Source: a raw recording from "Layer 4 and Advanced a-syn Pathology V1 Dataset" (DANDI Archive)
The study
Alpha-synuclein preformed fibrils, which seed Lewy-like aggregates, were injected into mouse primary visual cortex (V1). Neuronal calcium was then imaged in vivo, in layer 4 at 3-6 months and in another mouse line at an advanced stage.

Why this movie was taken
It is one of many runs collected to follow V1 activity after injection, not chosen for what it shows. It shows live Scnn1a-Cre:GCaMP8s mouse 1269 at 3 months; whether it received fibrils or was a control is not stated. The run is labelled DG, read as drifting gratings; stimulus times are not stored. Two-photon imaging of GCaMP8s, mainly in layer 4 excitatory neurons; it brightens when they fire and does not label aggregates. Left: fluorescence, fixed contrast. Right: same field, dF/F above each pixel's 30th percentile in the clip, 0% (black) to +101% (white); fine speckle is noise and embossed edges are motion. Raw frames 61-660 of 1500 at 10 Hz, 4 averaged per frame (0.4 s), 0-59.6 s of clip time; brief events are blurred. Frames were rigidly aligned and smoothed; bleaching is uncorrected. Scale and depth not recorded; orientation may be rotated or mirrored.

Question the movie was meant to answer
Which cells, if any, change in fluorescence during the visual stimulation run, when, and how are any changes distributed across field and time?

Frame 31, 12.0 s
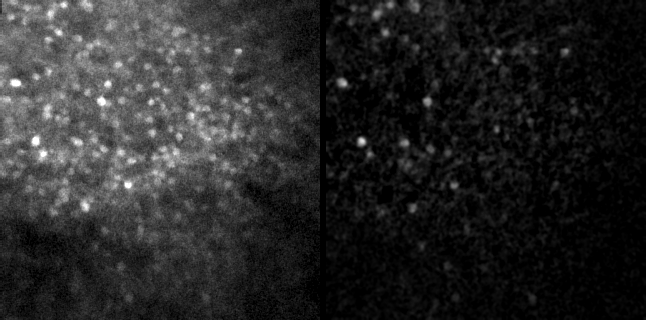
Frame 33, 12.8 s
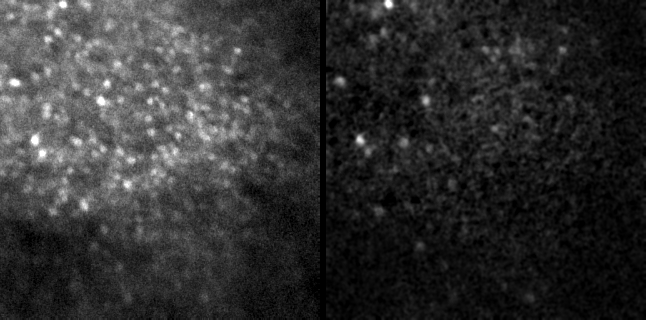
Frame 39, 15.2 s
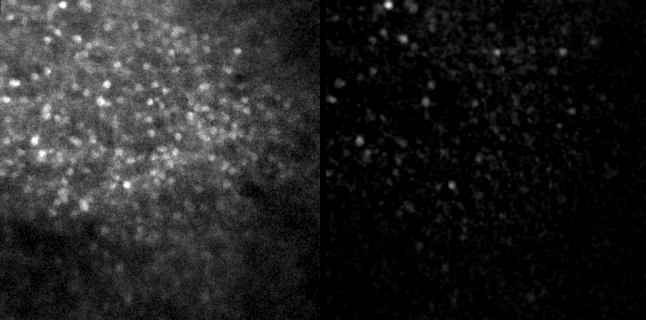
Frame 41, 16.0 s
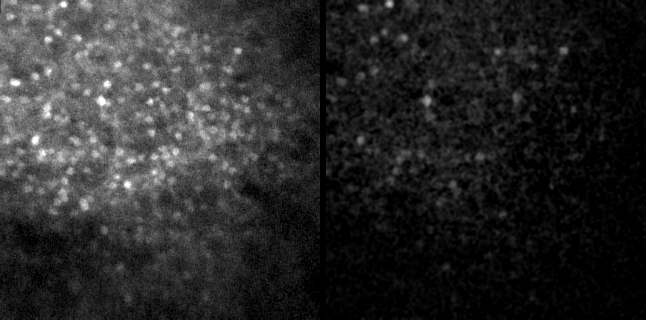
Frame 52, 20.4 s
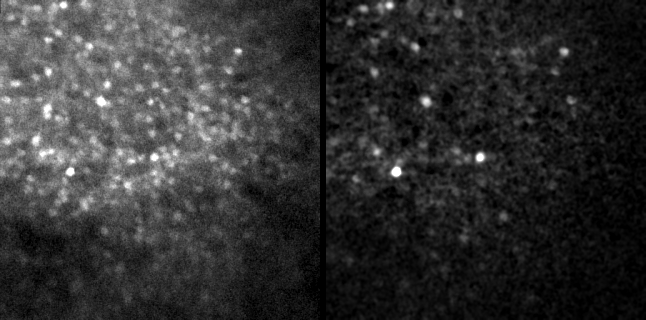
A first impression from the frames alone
A second, complementary set also recurs, so activity may alternate between two population states. The notes describe one recurring upper-dense group (about 27-45 s, then from 55 s). By position, the sheets suggest a counterpart that is on when that group is off. Two somata toward the sparse side are visible between about 10-12 and 25 s, nearly absent from 28 to 44 s, and back at about 46-54 s. An upper soma, strong at 22-25 s, is weak or absent from 29 to 44 s and strong again at 52-54 s. A soma near the lower edge is active at 11-15 s and again at 47-49 s, with looser timing. This gives an approximate B-A-B-A order (10-27, 28-45, 46-54, 55-60 s), which is more structured than independent turnover. Two competing ensembles or two repeated stimuli could produce it (inference). The main rival is the focal plane moving between two depths, because the notes suspect plane changes at 25-28 s and contrast shifts in quiet somata during the later switches.

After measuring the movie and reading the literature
Two brain-cell groups take turns being active
In one minute of mouse visual cortex, two intermingled sets of cells brightened in opposition through about two rounds, each state lasting roughly 5 to 16 seconds, but the cause is unknown and five other clips did not show it.

What is missing comes first: the full 150 s, a z-stack, and behaviour, eye and stimulus logs. The cause is therefore untested, and the excerpt holds only about two cycles.

Neurons in visual cortex often fire in groups. The question was whether a recurring group here has a counterpart active when the first is silent. In this clip it does. Of 347 somata, 14 formed set A and 25 set B by their behaviour at 12-44 s. Later, 13 of 14 A cells and 20 of 25 B cells moved as predicted. With cells, baselines and sets chosen before the cut, the two sets still opposed each other (r -0.88, -0.91 and -0.76 for three cuts). Sliding one whole set against the other matched this in 3-7% of shifts, so the support is moderate. B returns weakly: 6 of 25 cells regain more than 0.15 dF/F. None of five other movies shows it, and none shares this field.

Focus is the main rival. Background texture follows the two states, even in held-out time (0.96), and regressing it out removes most of the opposition. That result counts against me, but it is not specific. In all five other movies texture also follows activity (0.56-0.92), with similar size. Out-of-focus processes of active cells would do this (inference). In the images, somata and vessels stay the same, and changes are scattered and soma-sized. Three of 14 A and 6 of 25 B cells are bright while the texture is of the opposite kind, although four of those six B cells are at the transition. I put focus as main cause at 18%.

Single gratings are unlikely. A 4.0 s rhythm appears in 16-43% of active cells in the four other grating-labelled movies but in 2.9% here, near the 1.7% background. The neuropil carries it weakly, so the usual stimulus was probably on (inference), and the states outlast it. A slower or blocked protocol remains possible (17%).

My best account (55%) is a slow unrecorded variable, such as running, arousal, gaze or network state, moving two mixed subsets in opposite directions. Competition between them is not shown.

The nearest paper opened pairs activated and inactivated V1 sets, locked to gratings. Others describe V1 neurons with opposite locomotion correlation or lowered by running. What is left as new is the several-second opposition in a layer-4-targeted line, in 1 of 6 movies. The record reports no result and no paper was found. Injection status is unknown, so nothing here bears on synuclein.

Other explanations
1. Focal-plane change, about 18% as main cause. FOR, and stronger than I first said: texture >7 px from somata sorts into the two classes (within 0.977-0.993, between 0.958-0.980). Far from strong cells sorting shrinks but does not vanish: A1-A2 0.994 exceeds adjacent A1-B2 0.989; quiet somata A1-A2 0.978 against A1-B2 0.968. Quiet-soma changes in the two swaps correlate 0.53 (control -0.08). The B1-to-A1 texture axis tracks A-B in held-out time at 0.96, and regressing it out changes r(A,B) from -0.77 to about +0.33 over the clip (-0.23 to -0.31 at 45-60 s). Sharpness falls after 27 s. AGAINST: as a control, an activity-locked texture axis tracks activity in all 5 other movies too (0.56-0.92, similar size 0.10-0.23 of texture SD; here 0.99, the highest), so this is not specific to a two-depth switch and fits out-of-focus processes of active cells. Quiet somata also fail to group by state for B: B1-B2 0.955 is below B2-A1 0.968. Cells on at the opposite texture, separate A time courses and a one-frame jump of 0.72 in (100,121) at 7.6 s argue against depth alone. A small axial part is not excluded.
2. Slow or blocked stimuli, about 17%. FOR: A onsets about 27.5 s apart; no log. AGAINST: weak 4 s/2 s neuropil rhythm suggests the usual protocol; no lag peak above controls at 28-32 s; no trial-lag period. Lag similarity does exceed controls at about 36-44 s, unexplained.
3. Chance from slow traces, about 10%: group-shift null 3-7%.
4. Bleaching or global dips (5-18%): cannot raise one set as another falls; rejected as cause.
5. Fibrils: injection status unknown, untestable.

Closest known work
Nearest: PMC11015011 (opened, passages). Awake mouse V1 ensembles pair co-active neurons with a set selectively inactivated. Same: opposing sets in one V1 field. Differs: locked to grating orientation, ensemble responses about 1.6 s. Left as new: opposition lasting several seconds to about 16 s in a layer-4-targeted line, without visible locking to single gratings.
PMC8376248 (opened, passages): layer 2/3 V1 ensembles; the caption of Figure 1-figure supplement 4 describes neurons with positive and negative locomotion correlation in spontaneous activity, which may look similar. No two-set switching in the passages read.
PMC5030095 (opened, passages): locomotion raises many excitatory V1 neurons and lowers about 10% in darkness (layer 2/3); layer 4 called similar. No alternating states in the passages read.
PMC8643497 (opened, passages): striatal fibrils raise activity and whisking-linked correlation in somatosensory cortex; no opposing sets in the passages read.
PMC4338011 (not opened; opening): isoflurane raises V1 pair correlations.

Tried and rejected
Fixed recurrence at 28-32 s and 4 s trial lags: nothing beyond controls. Retest in another movie: no shared field. Lateral motion: epoch-mean offsets at most 0.13 px, and subpixel alignment left the near-cell texture sorting in place. Spatial domains: same-set neighbours 0.67 against 0.53, p 0.09. Random-label null: p <0.001 here but also p 0.001-0.03 in 4 other movies, so it is uninformative and not used. Withdrawn from my first draft: 'texture sorting vanishes away from active cells' and 'no visible grating rhythm'.
Processing: the dF/F panel's 30th-percentile baseline, with bleaching uncorrected, could exaggerate early cells and dark late frames, so traces came from the left panel with local background subtracted. Four-frame averaging blurs onsets to 0.4 s but cannot make 5-16 s states. The 8-bit display clips 0.1% of pixels, flattening peaks. Excerpting 60 of 150 s is the main limit: it could make slow drift look like alternation.

